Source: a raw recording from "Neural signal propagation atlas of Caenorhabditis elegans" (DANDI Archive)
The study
The authors activate single head neurons of immobilized, awake C. elegans one at a time with light, image calcium across the head, and compare how activity spreads with the anatomical wiring.

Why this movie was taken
It is one short excerpt of many recordings collected for the atlas, not chosen for what it shows. The animal is an L4 larva (worm 15, strain AML462, wild-type background) with nuclear GCaMP6s (brighter when calcium rises) and the light-activated actuator GUR-3/PRDX-2 in its neurons. Small spots are neuronal nuclei; much larger blobs are probably not neurons. Left: fluorescence. Right: change relative to the first 7 s, orange up, blue down, saturating at +/-100%, each frame averaged with the one before. Each frame is a maximum projection of about 25 planes, 2 volumes/s, 0 to 58.99 s. Two-photon pulses: 7.5 to 8.0 s aimed at AWCON (57% from left, 67% from top of each panel); 38.3 to 38.8 s at an unidentified neuron (53%, 57%). A ring marks the aim from 3 s before each pulse, red during it. Depth is lost; motion and bleaching are uncorrected, so movement gives paired orange and blue edges. A flash only during a pulse can be artefact. Scale not recorded.

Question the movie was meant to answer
Does calcium change in the targeted neuron or in other neurons around each pulse, and if so where, when and in which direction?

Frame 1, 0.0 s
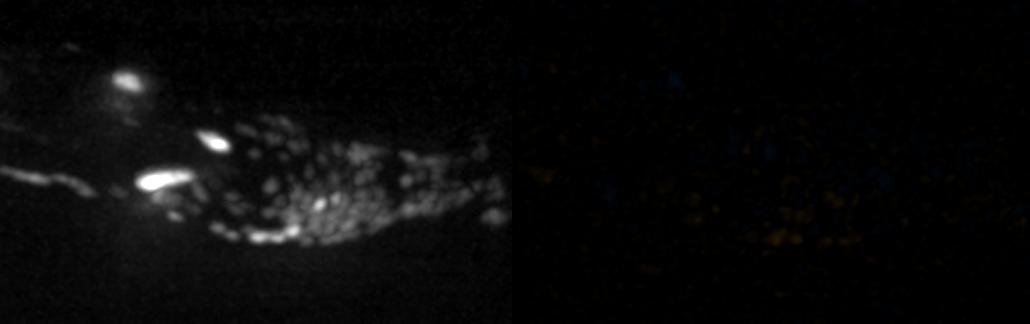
The head nervous system of an awake, immobilized larva is near its own baseline, before any stimulus. Most of the small nuclei belong to neurons of the head ganglia, packed around the pharynx and nerve ring, where their processes meet. The crowd thins toward what is probably the nose, and a line of nuclei along the probable ventral edge may include the retrovesicular ganglion. The few large bright bodies behind are probably non-neuronal, perhaps coelomocytes carrying a transgenic marker.

Neurons here communicate through synapses, gap junctions and released peptides, mostly with graded potentials. Depolarization opens calcium channels, and nuclear GCaMP6s reports the rise with some delay. AWCON is an olfactory neuron known from other work to be suppressed by odour and activated by its removal, and to signal to interneurons including AIY, AIB and AIA. Light acting on GUR-3/PRDX-2 should depolarize it without odour, testing which partners follow.

No large calcium change stands out: the change map is nearly dark, with only faint positive patches, mainly among ventral nuclei. These may be small spontaneous fluctuations, early bleaching or slight movement. Raw brightness differs between nuclei, but it mixes reporter expression, overlap in depth and calcium, so bright cells are not necessarily active.

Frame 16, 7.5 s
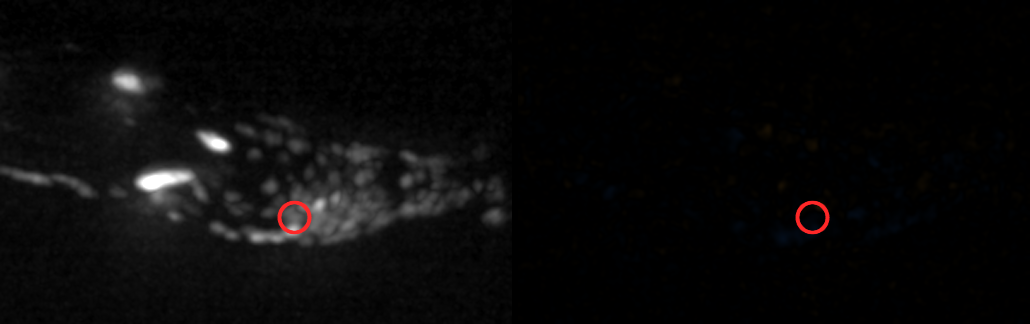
The head network has stayed close to rest up to the start of the pulse, and AWCON shows no calcium rise yet. The target site is as dark in the change map as before the pulse, and almost no other neuron shows a change that lasts. Scattered faint patches come and go within a second or two, no stronger than the ordinary flicker between volumes.

A silent first moment is expected. Light acting through GUR-3/PRDX-2, probably by way of hydrogen peroxide, must first depolarize the cell. Calcium must then enter, reach the nucleus and bind GCaMP6s, and averaging with the preceding volume dilutes any early rise. This frame therefore cannot show whether stimulation worked.

A few ventral nuclei are the exception: faintly positive at the start, they are now about 10 to 20% below their reference. Bleaching is a poor explanation, because the typical nucleus has not dimmed at all and the head has not shifted. These cells are more likely to be losing calcium on their own, perhaps relaxing from activity present or evoked when imaging began. Whatever the cause, the fall starts before AWCON is stimulated.

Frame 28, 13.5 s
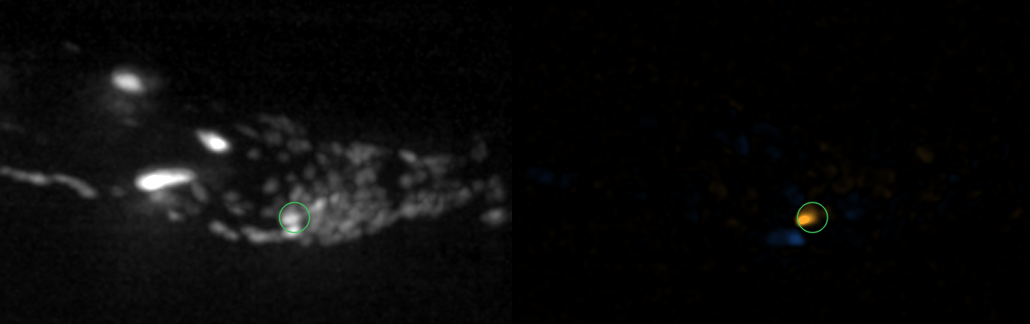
AWCON, or a cell immediately beside the aim point, has responded: calcium is faintly up by 8.5 s, doubles the nuclear signal by about 10 s, then stays near 130% above baseline through 13.5 s. Because this growth follows the end of the pulse, it is not a stimulation flash. GUR-3/PRDX-2 signalling has probably depolarized the cell and opened calcium channels. Lingering peroxide signalling, continued calcium entry and the slow release of calcium by GCaMP6s could all sustain the plateau. The signal peaks toward the posterior edge of the target, so a small offset or an overlapping neighbour remains possible.

Two ventral nuclei just behind it dim as the signal rises. The farther one is continuing a decline that predates the pulse. The nearer one was only slightly down, but loses about half its signal by 13.5 s, falling fastest while AWCON climbs. AWC is known to inhibit some partners through glutamate, such as AIA (PMC7644224), so inhibition is possible here; the early start of the decline argues against it as the whole cause. The typical nucleus keeps its brightness and the head barely shifts, so bleaching or lateral drift explains little.

A small anterior cell is also up by about 20%, a slow rise whose start cannot be fixed relative to the pulse. No widespread activation follows.

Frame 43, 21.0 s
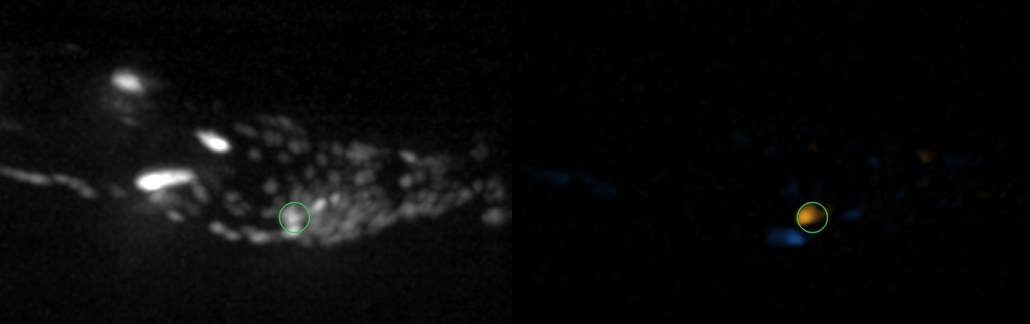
AWCON, or its immediate neighbour, holds calcium high for more than ten seconds after the pulse and only now begins to let it fall. The nuclear signal is highest near 17 s, about 150% above baseline, is still up by about 115% at 20 s, and has slipped to about 100% at 21 s. A half-second pulse outlasted this long suggests that the cell stays depolarized, perhaps through lingering peroxide signalling or its own calcium currents; GCaMP6s unbinding probably adds only part of the delay. The decline probably reflects channel closure and calcium pumping out, but it is too short so far to establish recovery.

The ventral nuclei just behind have lost roughly half or more of their signal, level off near 20 s, and do not recover as the target weakens. Neither bleaching nor lateral drift would single them out so strongly, so a sustained calcium fall is more likely; inhibition by AWCON remains unproven. A fainter dip just anterior to the target has deepened slowly to about 30%, but it too began before the pulse. The weak rise in the small anterior cell persists at about 25 to 30%, and another nucleus nearer the nose is up by about 20% since 14 s. Both are small and slow, and broad propagation remains absent.

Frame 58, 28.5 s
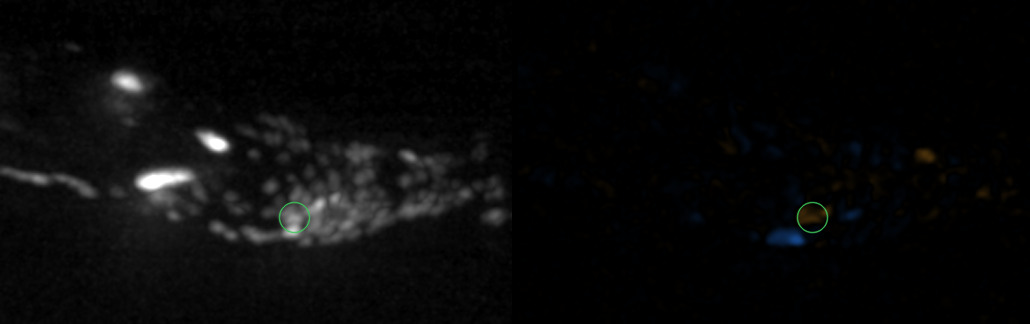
AWCON, or the neighbour sharing its site, is now clearing its calcium, confirming the recovery suspected at 21 s. The nuclear signal falls smoothly rather than in a step: from about 115% above baseline at 20 s to about 60% at 23.5 s and 40% at 28.5 s, some twenty seconds after the pulse. Depolarization has probably ended, with pumps and exchangers removing calcium. GCaMP6s unbinding and calcium exchange across the nuclear envelope may stretch the decline. The pace resembles AWC's own response to odour removal, which starts within a second, peaks within about 10 s and fades over roughly 40 s (PMC3426523), so the cell's intrinsic calcium handling may be shaping a response that light began.

The dimmed ventral nuclei do not rebound as the target fades. That weakens the idea that they are held down by AWCON's ongoing activity, and favours a slow independent calcium decline, although long-lasting peptide inhibition remains possible. The small anterior cell keeps climbing while AWCON declines, reaching about 50% above baseline. It could be a delayed downstream response, but a slow spontaneous rise fits equally well. No broad wave of activity accompanies the recovery.

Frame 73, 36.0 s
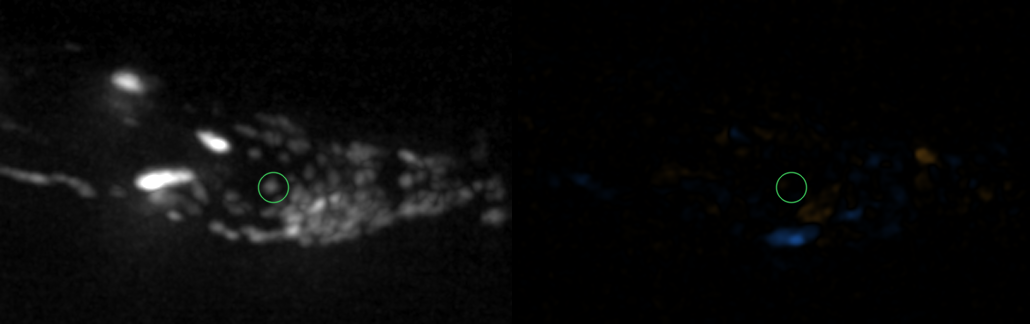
The head network settles into a quiet state between stimuli, and AWCON, or its neighbour, goes on recovering. Its signal falls from about 40% above baseline at 28.5 s to about 15 to 20% at 36 s, the tail of the same smooth decline, so calcium is still being cleared or the reporter is still letting it go. A faint signal on its anterior side stays nearly level, near 20%, and may belong to an overlapping neighbour.

The ventral nuclei behind AWCON stay dim, and the small anterior cell stays raised near 50% without growing further. Neither follows AWCON's recovery, so neither behaves like a partner driven moment by moment by its activity; slow independent changes or lasting peptide effects remain possible.

A second group of nuclei, bright since the start and just anterior to AWCON's site, may be beginning to lose signal in the last second or two of this interval. The drop is still small.

The next target, still unstimulated, is a nucleus standing apart from the dense ganglion. It shows no calcium change from baseline, so neither AWCON's response nor its recovery visibly engaged it. Its isolation should make a coming response easier to assign.

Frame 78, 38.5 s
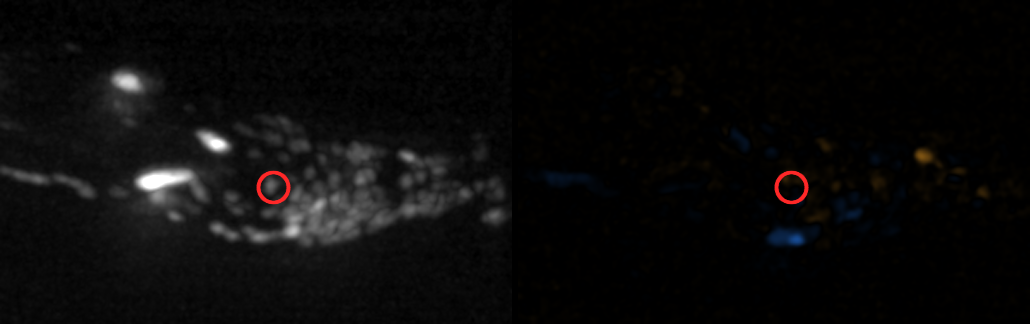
The second target neuron is still at rest as its pulse begins: its nucleus stays as dark in the change map at 38.5 s as it was before. As with AWCON, this silence says little about whether stimulation worked, because GUR-3/PRDX-2 signalling, calcium entry and GCaMP6s binding need more time. The lack of an immediate flash does mean that any later rise is less likely to be a light artefact.

AWCON, or its neighbour, is nearly back to rest, with a residue of little more than a tenth of its baseline. The first response should therefore overlap little with the second.

The clearest change is just anterior to AWCON's site, where at least two nuclei that were bright from the start have now lost about a fifth of their signal. Their decline began before 37 s, ahead of this pulse, so the pulse cannot have started it. Neighbouring nuclei keep their brightness, so these cells are more likely to be losing calcium than bleaching.

The ventral nuclei stay dim and the small anterior cell has risen a little further, to about 70%, so all of these cells enter the trial away from their original baseline. Other anterior nuclei show weak positive patches at 38.5 s, but these are close to flicker and too early to attribute to the pulse.

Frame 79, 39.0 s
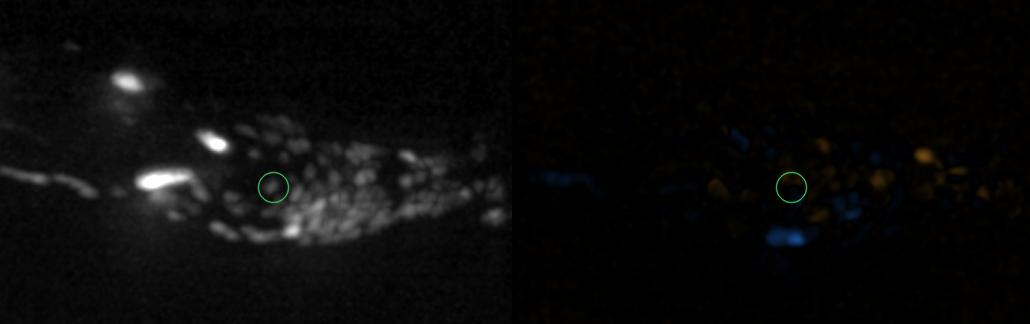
The second target neuron still shows no calcium rise at 39.0 s, the first volume after its pulse. Its nucleus stays near baseline in the change map and, if anything, looks slightly dimmer and reshaped in the raw fluorescence. With AWCON, or its neighbour, the rise was only faint by 8.5 s and steepened later, so this silence does not yet mean failure. GUR-3/PRDX-2 signalling may still be depolarizing the cell, and averaging with the preceding volume would hide a small first step.

A faint positive patch appears posterior to the target, and one among the anterior nuclei strengthens slightly. Synapses could relay signals this fast, but with no visible response in the target, flicker is likelier; the posterior patch borders a very bright body, where slight movement could also create it.

The ventral nuclei remain dim, the small anterior cell stays raised, and AWCON's site keeps only a trace. None visibly responds to the pulse.

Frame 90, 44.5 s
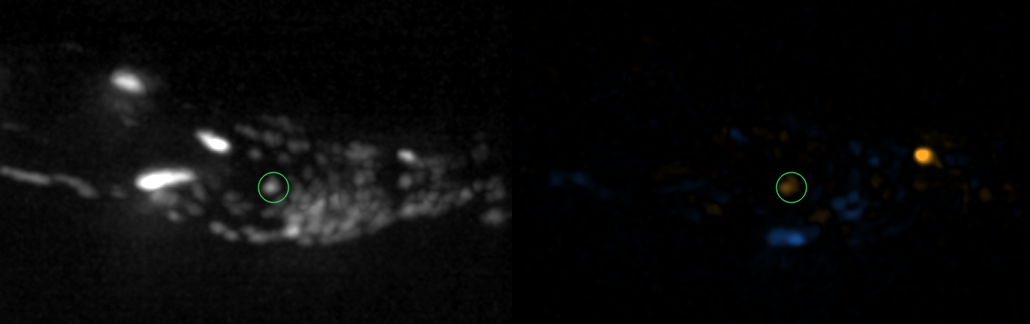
The second target neuron only now begins to raise its calcium clearly, about six seconds after its pulse. Its nucleus shows nothing beyond flicker through 43.5 s, then is up by roughly 80% at 44.5 s and brightens in the raw fluorescence. AWCON, or its neighbour, rose within a second or so of its own pulse, so this response is either unusually slow, perhaps from gradual GUR-3/PRDX-2 depolarization reaching a calcium-channel threshold, or partly spontaneous or network-driven.

The small anterior cell acts first: raised but steady near 70% to 41 s, it climbs sharply from 42 s and passes 150% by 43.5 s. Having no matching negative edge, this looks like real calcium entry, not drift. It precedes the target's visible rise by about two seconds, so simple relay is not supported, although a small earlier rise in the dim target could be lost in flicker, and voltage or peptide signals could have spread before nuclear calcium rose. Spontaneous activity or stray light are alternatives.

The bright nuclei just anterior to AWCON's site keep losing signal, now down by about a third or more. Their decline began before the pulse and does not change pace when the target or the anterior cell rises, so it looks independent. The patches at 39.0 s faded within a second, fitting flicker. The ventral nuclei stay dim, and no broad wave follows.

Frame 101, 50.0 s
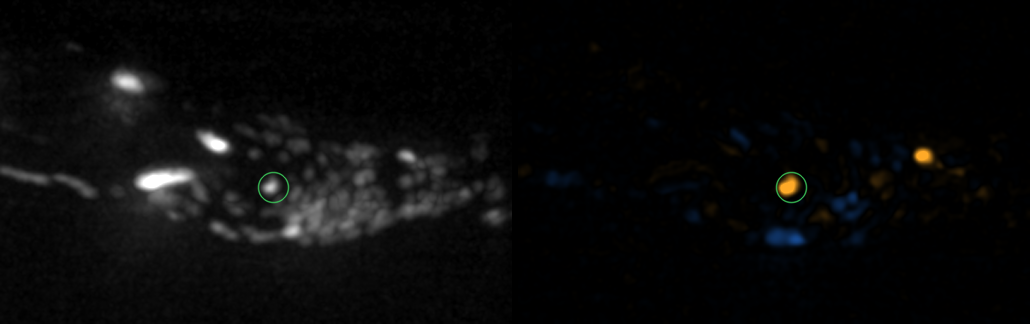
The second target neuron is now strongly active, and its calcium is building up over many seconds rather than in one burst. Having roughly doubled its nuclear signal by 45 to 46 s, it climbs more slowly to about 170% above baseline at 50 s, nearly twelve seconds after its pulse. It flickers strongly between volumes, with a low one at 46.5 s and a high one at 47.5 s, so the apparent jump by 48 s cannot be told from a noisy steady climb. The nucleus brightens without a matching negative edge, so calcium entry is more likely than drift. A slow depolarization that keeps calcium channels open, added network input or spontaneous activity could all produce such a climb. The long delay keeps direct GUR-3/PRDX-2 activation unproven.

The small anterior cell levels off at about 170 to 190% and shows no step as the target continues to climb. The two cells therefore differ in pace as well as in onset, though shared input with different time courses remains possible.

A nucleus between them is up by about 20 to 30% around 47 to 49 s, but too inconsistently to call recruitment. The nuclei just anterior to AWCON's site slow in their decline, now 40 to 50% down, and the ventral nuclei stay dim. AWCON's site is back at baseline, and no broad activation follows.

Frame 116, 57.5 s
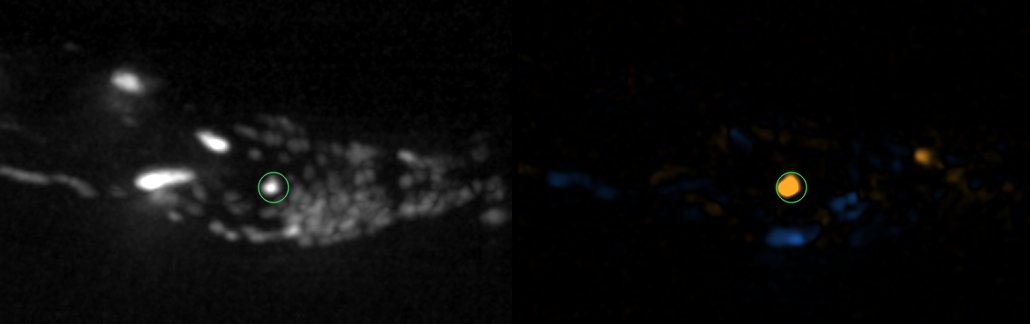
The second target neuron and the small anterior cell now part ways: the target is still loading calcium nearly nineteen seconds after its pulse, while the anterior cell is recovering. The target's nuclear signal climbs from about 170% above baseline at 50 s to about 300% at 57.5 s, a rise hidden in the saturated change map but clear in raw fluorescence. At a similar delay, AWCON, or its neighbour, was already clearing calcium. The target is therefore probably still depolarized, by lingering GUR-3/PRDX-2 signalling, its own calcium currents or network input.

The anterior cell's calcium slips from about 53 s and halves, from about 180% at 52 s to about 90% at 57.5 s. Because it rose before the target and falls while the target strengthens, it is not simply following the target's calcium. A separate spontaneous event or a brief shared trigger fits better, although an adapting or transient synaptic response remains possible.

The nuclei just anterior to AWCON's site have levelled off at roughly half their starting signal, and the ventral nuclei stay dim. Neither group reacts to this strong activity, and no other neuron is clearly and lastingly recruited.

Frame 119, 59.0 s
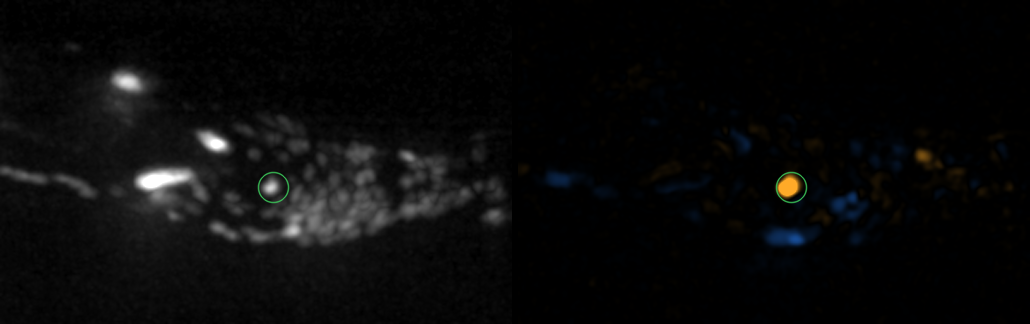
The second target neuron keeps its calcium high to the end of the recording, more than twenty seconds after its pulse, with no sign of recovery that can be trusted. Its nucleus looks dimmer in raw fluorescence at 59.0 s, but an equally dim volume at 56.0 s was followed at once by a brighter one, so this is within the cell's ordinary flicker. Depolarization has probably not ended, in contrast to AWCON, which was already well into recovery this long after its own pulse.

The small anterior cell continues its separate recovery, down to about 70% above baseline, close to the level it held before its sharp rise. Faint patches of both signs among the other anterior nuclei at 59.0 s fit flicker or small movement. The ventral nuclei and the group just anterior to AWCON's site stay dim.

Over both trials, calcium rose at each aim point, promptly at AWCON's and late at the second, but no neuron can confidently be called a downstream follower. Repeated trials would be needed to separate weak propagation from spontaneous activity.

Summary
The larva's head neurons signal through graded voltage, synapses, gap junctions and peptides. Light acting on GUR-3/PRDX-2 should depolarize one cell, and nuclear GCaMP6s reports the calcium that follows, with a delay. The network was near rest until 7.5 s, apart from a few nuclei already dimming. After its pulse, AWCON, or a neighbour sharing its site, raised calcium faintly at 8.5 s and doubled its signal by about 10 s. It was highest near 17 s, then declined smoothly from about 20 s, to 40% above baseline at 28.5 s and little more than 10% at 38.5 s. Two ventral nuclei behind it lost half or more of their signal by 20 s and never recovered.

The second target stayed silent after its pulse until about 44 s, then climbed gradually to about 300% above baseline, with no trustworthy decline by the end. A small anterior cell, rising slowly through the first trial, climbed sharply at 42 s and declined from about 53 s. Bright nuclei just anterior to AWCON's site began to dim at about 34 s, before the second pulse, and lost about half their signal. The long responses probably reflect sustained depolarization, with reporter unbinding adding a smaller part. No broad wave spread through the head.

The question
Partly. Calcium rose at both aim points. The AWCON-site response is convincing: it began within about a second, grew after the light ended, and later recovered (8.5 to 28.5 s; strong at 21.0 s). The second target also rose, but six seconds late (absent at 38.5 s, clear at 44.5 s, still high at 59.0 s), so direct activation is unproven. Elsewhere, the small anterior cell rose strongly after the second pulse, about two seconds before the target's visible rise. The ventral nuclei and the group anterior to AWCON dimmed, but both declines began before the pulse nearest to them. None can be firmly assigned to propagation. With one trial per target, no unstimulated control and depth lost, this movie cannot separate weak connections from spontaneous activity. Slow rises and falls of comparable kind occur in other animals of the same dataset.

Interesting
1. The second target rises late and keeps climbing (44.5 to 57.5 s), unlike AWCON, whose time course resembles its natural response to odour removal: onset within a second, peak within about 10 s, fading over roughly 40 s (PMC3426523). A slow depolarization may cross a calcium-channel threshold, or the rise may be network-driven or spontaneous. The delay is clear; the cause is uncertain. Repeat the pulses, include sham pulses, and compare *unc-13* mutants, in which synaptic release is largely blocked.

2. The small anterior cell activates before the second target and recovers while that target stays high. It could receive fast voltage or peptide signals, respond to stray light, or be spontaneously active; its slow rise long before the second pulse favours the last. I am confident of the order of the strong rises, not of any link. Identify the cell, stimulate it directly, and test *unc-31* mutants, which have impaired peptide release.

3. Two groups of nuclei that were bright at 0.0 s dim at different times: the ventral pair from before 7.5 s, mostly by 20 s, and the group anterior to AWCON from about 34 s. The typical nucleus does not dim, and the head shifts by less than a nucleus's width, so bleaching and lateral drift are poor explanations. They may be active cells switching off one after another. The nearer ventral nucleus falls fastest while AWCON rises, and AWC can inhibit partners such as AIA through glutamate (PMC7644224), so inhibition could have hastened that fall; my confidence in this is low. Image without pulses, with a calcium-insensitive nuclear marker, then pulse AWCON repeatedly and test glutamate-release mutants.

